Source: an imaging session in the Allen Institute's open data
# The top of layer 2 changes its cast with each stimulus, and one cast returns after its stimulus has gone

For five minutes, a still mouse watched photographs flash by. About a hundred neurons near the surface of its primary visual cortex, nearly silent for most of the hour, fired throughout. When the photographs ended they fell quiet, and other cells took up the next stimulus. Then, 58 seconds later, in a blank gap between gratings, 23 of the photograph cells fired together, almost alone. Such selective bursts came nine times in six minutes and at no other point in the session.

The bursts stand out because of a more basic property of this tissue. Each kind of visual stimulus drove its own, largely separate group of cells. Even the grey screen and darkness each kept a few particular cells busy.

## The circuit and the experiment

Layer 2/3 of visual cortex receives input from layer 4, reworks it through local excitation and inhibition, and sends the result to other cortical areas. Its upper edge borders layer 1, where feedback from those areas arrives. This session, from the Allen Institute's V1 Deep Dive project, crosses that border in one adult male mouse. Six planes, 50 to 130 µm deep, were each imaged six times a second. The top plane held no cell bodies. The five below held 6, 23, 63, 144 and 206 detected neurons, or 442 in all, with cells seen in two planes counted once.

The neurons were excitatory and carried the calcium indicator GCaMP6s. It reports bursts of spikes better than single spikes, so "silent" here means without visible transients. A cell counts as "active" when its fluorescence, cleared of the glow from surrounding fibres (the neuropil), stands four times above its noise.

The mouse had no task. It saw five kinds of stimulus: drifting gratings filling the screen, the same gratings in a 30° patch, sparse bright and dark spots, a two-minute film, and 118 photographs at three per second. The photographs came in one block, and the others in two blocks 19 to 44 minutes apart. There were also five minutes of grey screen and a loop of 12 of the photographs repeated 40 times. The mouse ran for only about 16 seconds, so this is a portrait of cortex at rest. All measurements below come from this one session.

## 1. Five kinds of stimulus drive five groups of cells

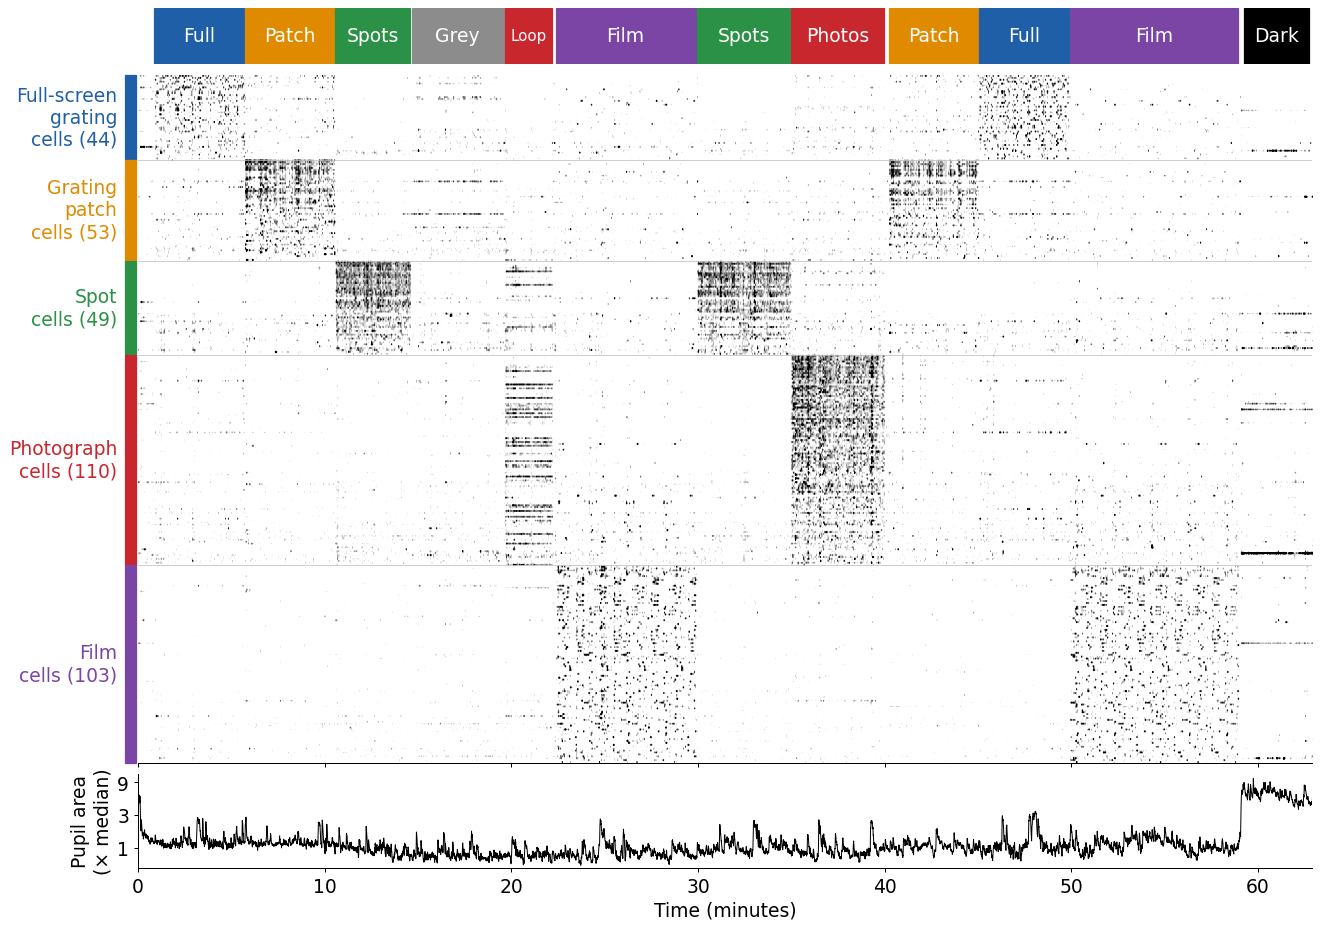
Each row above is one cell, with dark marks for activity. Of the 442 cells, 359 were active more than 5% of the time during the first showing of at least one kind of stimulus. Sorted by their favourite, they made up 110 photograph cells, 103 film cells, 53 patch cells, 49 spot cells and 44 full-screen grating cells.

The second showing tests that sorting (for photographs, the second half of the block). In it, 92% of the cells kept their favourite, where chance would give 23%. The median cell gave 88% of its active time to that one kind. Groups vanished and returned with their stimulus, which drifting focus cannot explain, and about 80% of cells kept their favourite even without the neuropil correction. The groups were intermingled: close neighbours shared a group 25% of the time, against 23% by chance.

The split between the two natural stimuli is the surprise. Photograph cells were active 36% of the time during photographs and 1.6% during the film. Film cells were active 13% of the time during the film and 1.0% during photographs. Both groups carried detailed information. Of the photograph cells, 95 distinguished between pictures, and the median film cell repeated its time course across blocks with a correlation of 0.89.

A cell might look like a specialist merely because its one trigger feature happened to occur in one stimulus. But the preference carried over to new material. Of cells active during one half of the pictures, about 74% were active during the other half, and only 16–19% during a given minute of film. Of cells active in the film's first minute, 56% were active in its second, and about 22% during photographs. Content still mattered, since the 12-picture loop recruited only 51 of the 110 photograph cells. It also recruited about 20 spot cells, a similar share of their group.

The boundaries are not absolute. Among cells active over 5% of the time in both showings of a stimulus, 83% met that standard for one kind only. If each kind had picked its cells independently, 64% would have. With a lenient 1% standard, the figure was 53%, against 34% by chance. The indicator exaggerates the gap between weak and strong firing, and cells that never fired would have been missed.

Other work found that stimulus category is easier to read from superficial than from deep populations (Esfahany et al., 2018). It also shows that similarly responding cells connect preferentially (Ko et al., 2011), and that a stimulated group suppresses most cells beyond its immediate surroundings (Oldenburg et al., 2024). Selective excitation under broad inhibition could turn modest input biases into sharp divisions. My guess is that the bias separating photographs from film concerns timing, abrupt replacement versus continuous motion. These groups need not be fixed cell types.

## 2. Photograph cells reactivate for six minutes

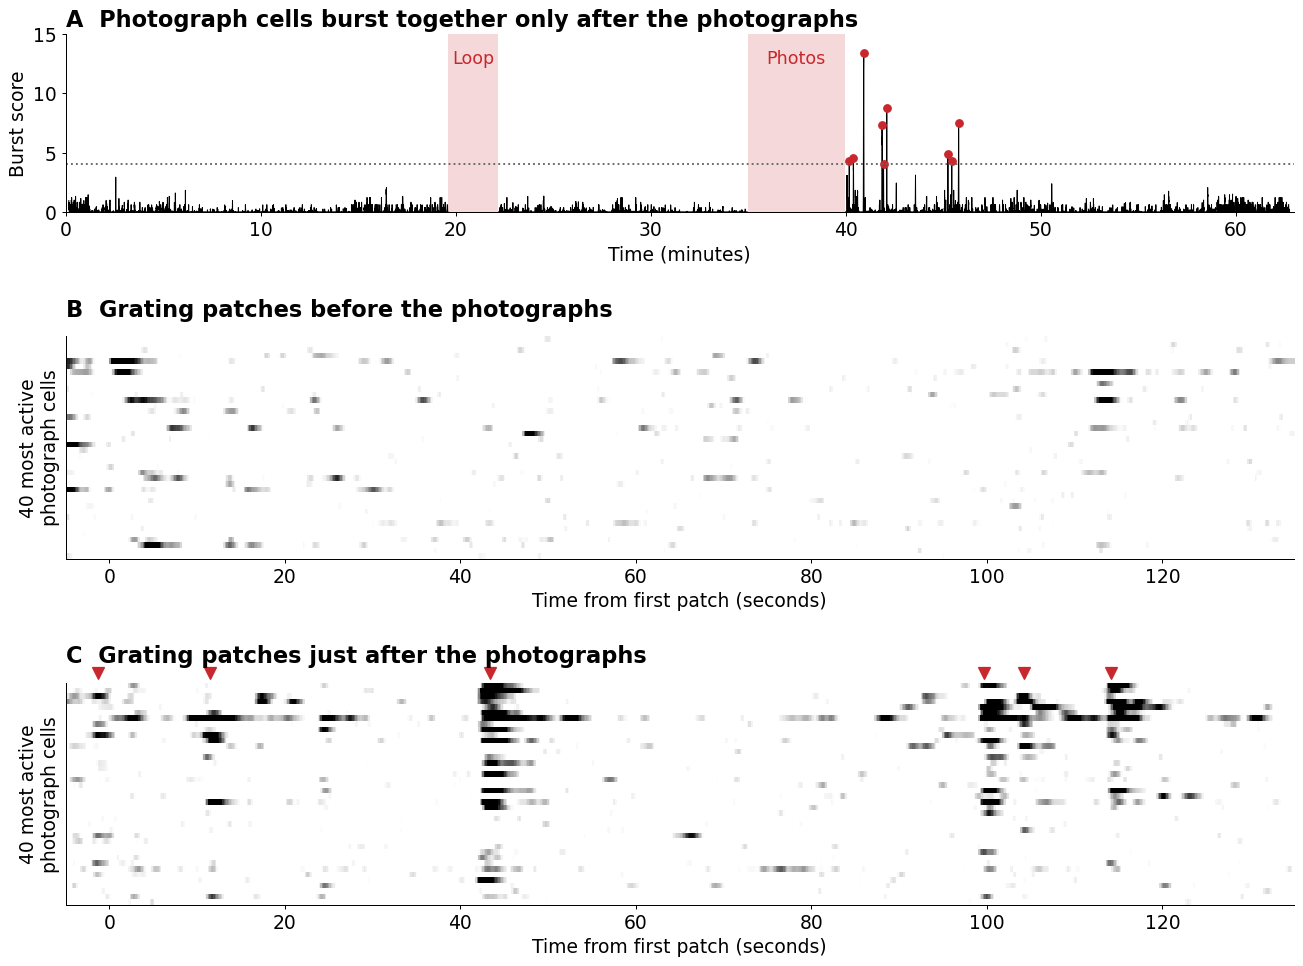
The score in panel A measures how strongly the cells switching on at each moment are concentrated in the photograph group. The dotted line marks odds of one in 10,000. Nine bursts crossed it, five of them narrowly, between 13 and 350 seconds after the last photograph. None did in the other 49 minutes without photographs, when photograph cells sometimes fired together but only amid other cells. Those minutes included the same kinds of grating, shown earlier in the session (compare B with C).

Each burst recruited 7 to 23 photograph cells, across two to four planes, within about a second. Photograph cells were a quarter of the population but supplied 109 of the 119 activations. Their fluorescence rose by 16–30%, comparable to the 22% typical of their responses to real pictures. When each cell's activity was shifted independently in time, 1,000 shuffles yielded a single burst in total.

The bursts drew on the cells that had just been driven hardest. The more active a cell had been during the 118 photographs, the more bursts it joined (rank correlation 0.65), and about half of the group joined none. Activity during the loop, some 20 minutes earlier and with only 12 pictures, predicted nothing (0.00). Four bursts also resembled the response to a particular picture, with correlations of 0.45–0.70, against about 0.26 for the best match after exchanging similarly active cells. The other five matched weakly or not at all. The matched pictures were among the most effective, so cells with shared preferences may simply ignite together.

The wheel was still during every burst, and the eye camera registered no blink, though gaze direction is unknown. The surrounding neuropil rose far less than the cells did. The pupil was 11% smaller in area than usual for that period. Drowsiness alone was not enough, however: the pupil was smaller still during the earlier grey screen, which produced no such bursts.

The bursts may have had a cue, since eight of the nine fell within grating blocks. Seven began on grey, mostly just after a grating ended, which is also when a burst stands out best. Four came during or just after the same drift direction. A grating may therefore trigger a burst, although that direction triggered none before the photographs. The effect was also not general. No such run of bursts followed the loop or the film. Patch cells burst once on the grey screen. Spot cells had one clear burst, 33 seconds after their first block, but also a smaller one before any spots had been shown.

Recently evoked patterns are known to recur in the visual cortex of anaesthetised rats (Han et al., 2008), and during sleep in step with the hippocampus (Ji and Wilson, 2007). The bursts here look like a waking relative, made of identifiable cells and surfacing between unrelated stimuli. A plausible mechanism is that five minutes of joint firing briefly strengthens the cells' connections or raises their excitability, so that a weak input or a lull in competition lets them ignite. One episode cannot establish this, nor any role in memory.

## 3. Cells that map the spots ignore gratings in the same place

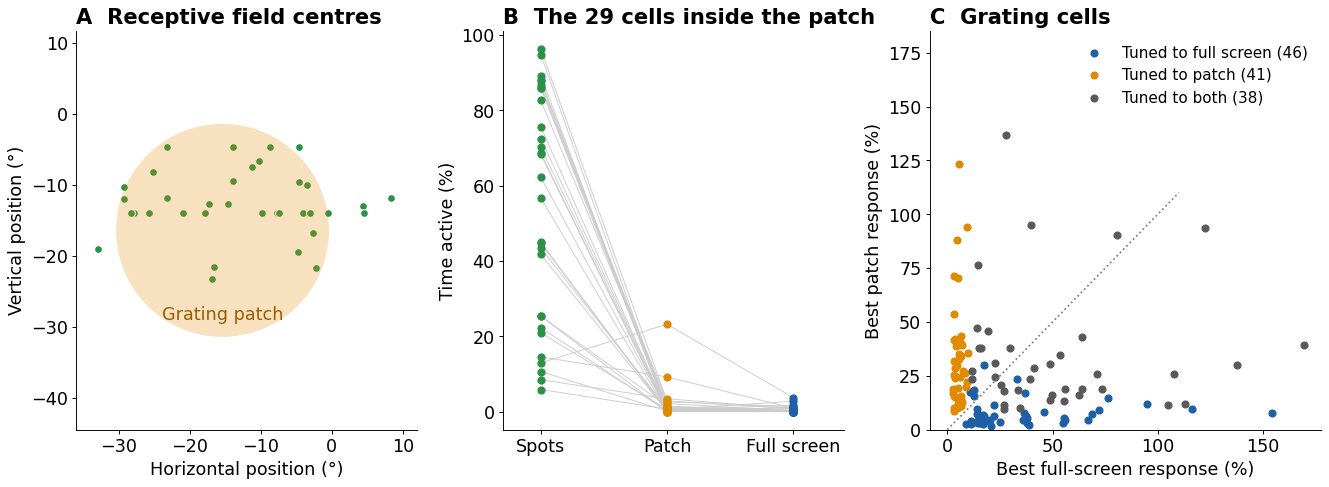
Only 36 cells had a clear receptive field, meaning a location where a spot reliably drove them. Time-shifted data gave fewer than one. Of the 36, 34 belonged to the spot group. Eighteen answered only dark spots, 11 only bright spots and seven both.

Twenty-nine of these fields were centred inside the grating patch (A), with the spot grid oriented on the assumption that the patch was aimed at this piece of cortex. The cells should have been well placed to see it, and the full screen covered their fields in any case. Yet they were active 55% of the time during spots, 1.8% during the patch and 0.5% during full-screen gratings (B). Only one was tuned to the patch gratings.

In the textbook account of a simple cell, the map of bright and dark regions predicts the favourite grating. Here the cells with a measurable map and the cells with a favourite grating were almost entirely different. Perhaps the spot cells are so strongly inhibited by nearby contrast that even 30° is too large, while grating cells need more input than one spot supplies. Alternatively, spot cells may need faster change than these gratings, which drifted at only one cycle per second.

## 4. Enlarging a grating changes which cells respond

Seventy-nine cells were tuned to the patch and 84 to the full screen, but only 38 to both (C, where responses are percentage rises in fluorescence). In trials not used to choose their favourite grating, half of the patch-tuned cells lost more than three quarters of their response when it filled the screen. This is classic surround suppression. The neuropil responded about as strongly to the patch as to the far larger stimulus.

The reverse was just as common. Of the cells tuned to the full screen, 57% lost more than three quarters of their response when the grating shrank to the patch. Orientation preference survived the change: 35 of the 38 shared cells kept it to within 15°. Full-screen responses were the more selective, with a median of 0.83 against 0.68 on a scale where 1 means a single orientation. Within the shared cells the gap was about half as large.

Somatostatin interneurons pool activity over large distances and contribute to surround suppression (Adesnik et al., 2012), which is stronger in stationary mice (Ayaz et al., 2013). They probably silence the patch cells. The cells that replace them may depend on long-range excitation. Some may simply look at the patch's edge or beyond it, since their fields could not be mapped.

## 5. Arousal amplifies the group that is already driven

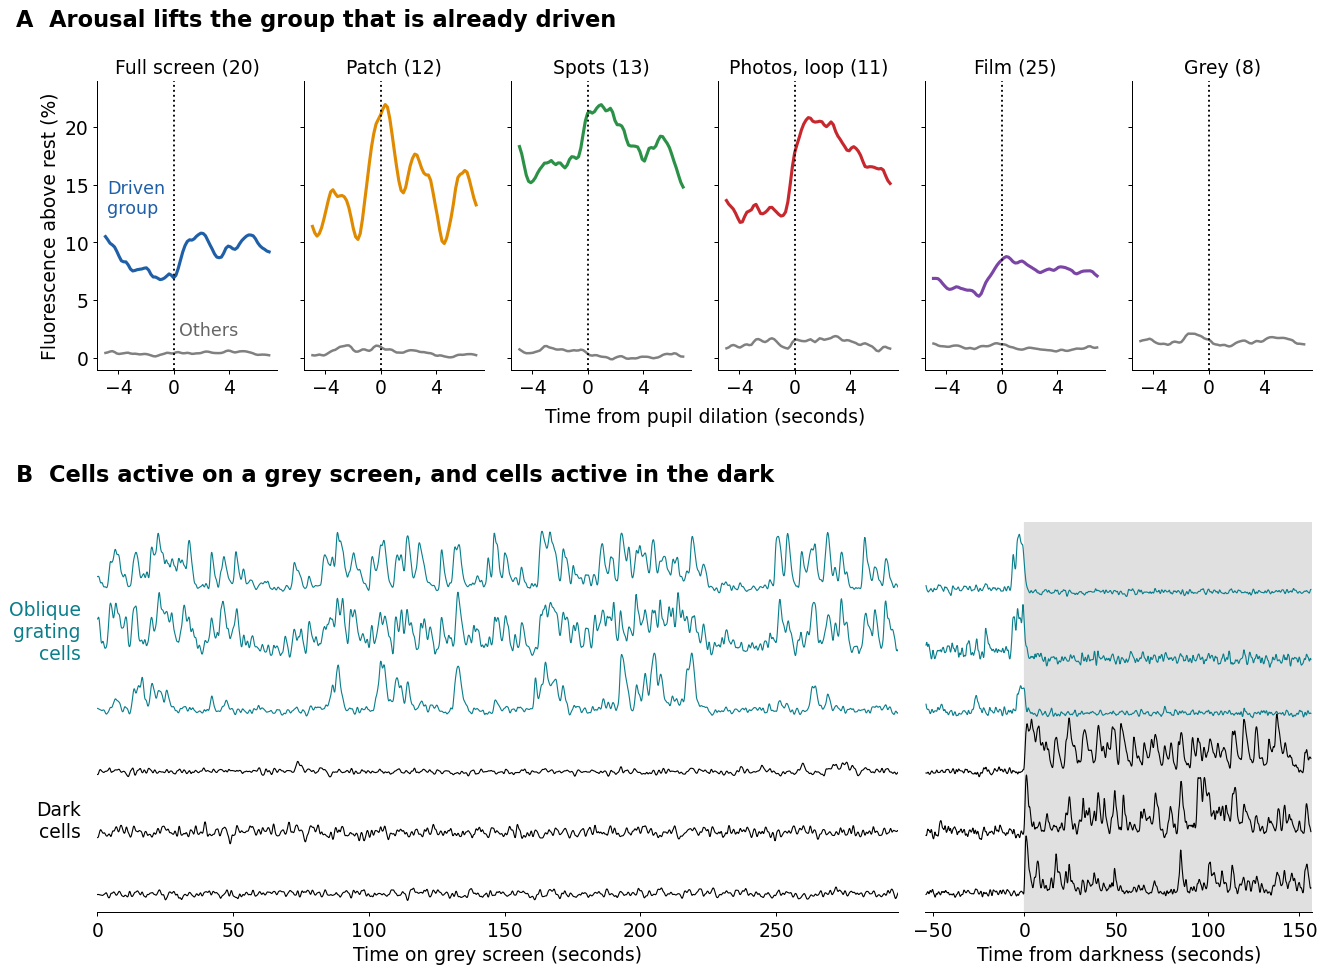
There was too little running to measure its effect on single cells. But the pupil dilated abruptly 94 times, typically by 60% in area. Panel A aligns activity to 89 of these dilations by kind of block, with their numbers in brackets. The driven group rose, least reliably for the full screen, while the other groups stayed near rest.

Comparing the largest with the smallest quarter of pupil sizes for the same stimulus, activity was 37% higher in photograph cells and 33% higher in both film and patch cells. Full-screen cells showed no reliable change. Spot cells, whose stimuli could not be matched frame for frame, gained 20%. In all, 285 of the 359 cells moved upward. On the grey screen, eight dilations produced no reliable rise in any group.

In most groups, then, arousal behaved like a gain on visual drive, and it left the division of labour intact. Brain movement or a shared glow would not have picked out a different intermingled group in each block. Rapid dilations are known to track noradrenergic input to cortex (Reimer et al., 2016), which is a likely cause. A wider pupil also admits more light, and eye movements may accompany it, so the retina could contribute.

## 6. Grey and darkness keep different cells busy

The most unusual cells were busiest when there was supposedly nothing to see (panel B above). Twelve of the cells tuned to full-screen gratings preferred one oblique orientation. They were active 22% of the time on the grey screen, against 2.4% for the 72 cells preferring other orientations (p < 0.001). Six of them carried most of this activity. The two most active lay far apart and at different depths, yet rose and fell together with a correlation of 0.76. The median pair of cells gave 0.02.

This could be a connected assembly igniting by itself. But its advantage disappeared in darkness, when both sets were active under 4% of the time, and those two cells stopped altogether. My guess is that they were seeing a faint oriented feature of the lit display. If so, part of what passes for spontaneous activity on a grey screen is vision.

The darkness came in the last four minutes, judging by a sixfold increase in pupil area and a drop in background light. Seventeen cells were then active more than a quarter of the time, and none of them had reached that level on grey. Four were active for roughly half of the darkness or more, but under 2% of the preceding hour. The most extreme went from 1.2% to 89%, and was still at 78% in the final minute or so.

These four would have passed as nearly unresponsive under the standard stimuli. They started abruptly as the light went and kept producing separate transients. The wheel was no longer recorded, so movement could have contributed. But the session also opened with about six seconds of apparent darkness, in which the 17 cells were active 30% of the time, against 1% for the rest. Sustained input from the retina's OFF pathway, or release from light-driven inhibition, could explain them.

## 7. The previous stimulus matters a little, and the previous minutes more

A grating left a small trace on the next one, a second later. After a grating of the same orientation, cells reached their usual fluorescence, but part of it was calcium left over from the first. Allowing for that, responses were about 85% of their usual size for the full screen and 90% for the patch. Only the full-screen responses were reliably smaller than those after very different orientations, a sign of mild orientation-specific adaptation.

Photographs, which came without gaps and in two fixed orders, showed no clear effect of context. A cell's best pictures in one order drew 16% less response in the other. But lingering calcium from the preceding picture could contribute, and the difference was no longer statistically reliable in trials that began with the cell quiet.

Slower changes were larger. Patch cells lost 27% and 31% of their activity from the first to the last minute of their two blocks, recovering in between. Photograph cells lost 29% and spot cells about 18%, while full-screen cells showed no consistent decline. The patch and photograph declines remained after allowing for pupil size, so adaptation is a likelier cause than fading arousal. Even so, the cells driven by the loop kept 85% of their activity from its first ten cycles to its last ten. Repetition turned a group down without handing the stimulus to another.

## What this suggests about the circuit

In this resting mouse, the kind of stimulus largely decided which cells at the top of layer 2 fired strongly. Content decided when they fired, and arousal adjusted how much. Any single kind of stimulus left most of the cells looking unresponsive, although about four in five were well driven by something.

The photograph cells suggest that the circuit's state can outlast its input. The cells that had just worked hardest were also the ones that fired together again, minutes later, while the cortex was busy with something else. Whether local synapses hold that trace, or feedback through layer 1 calls it up, remains open.

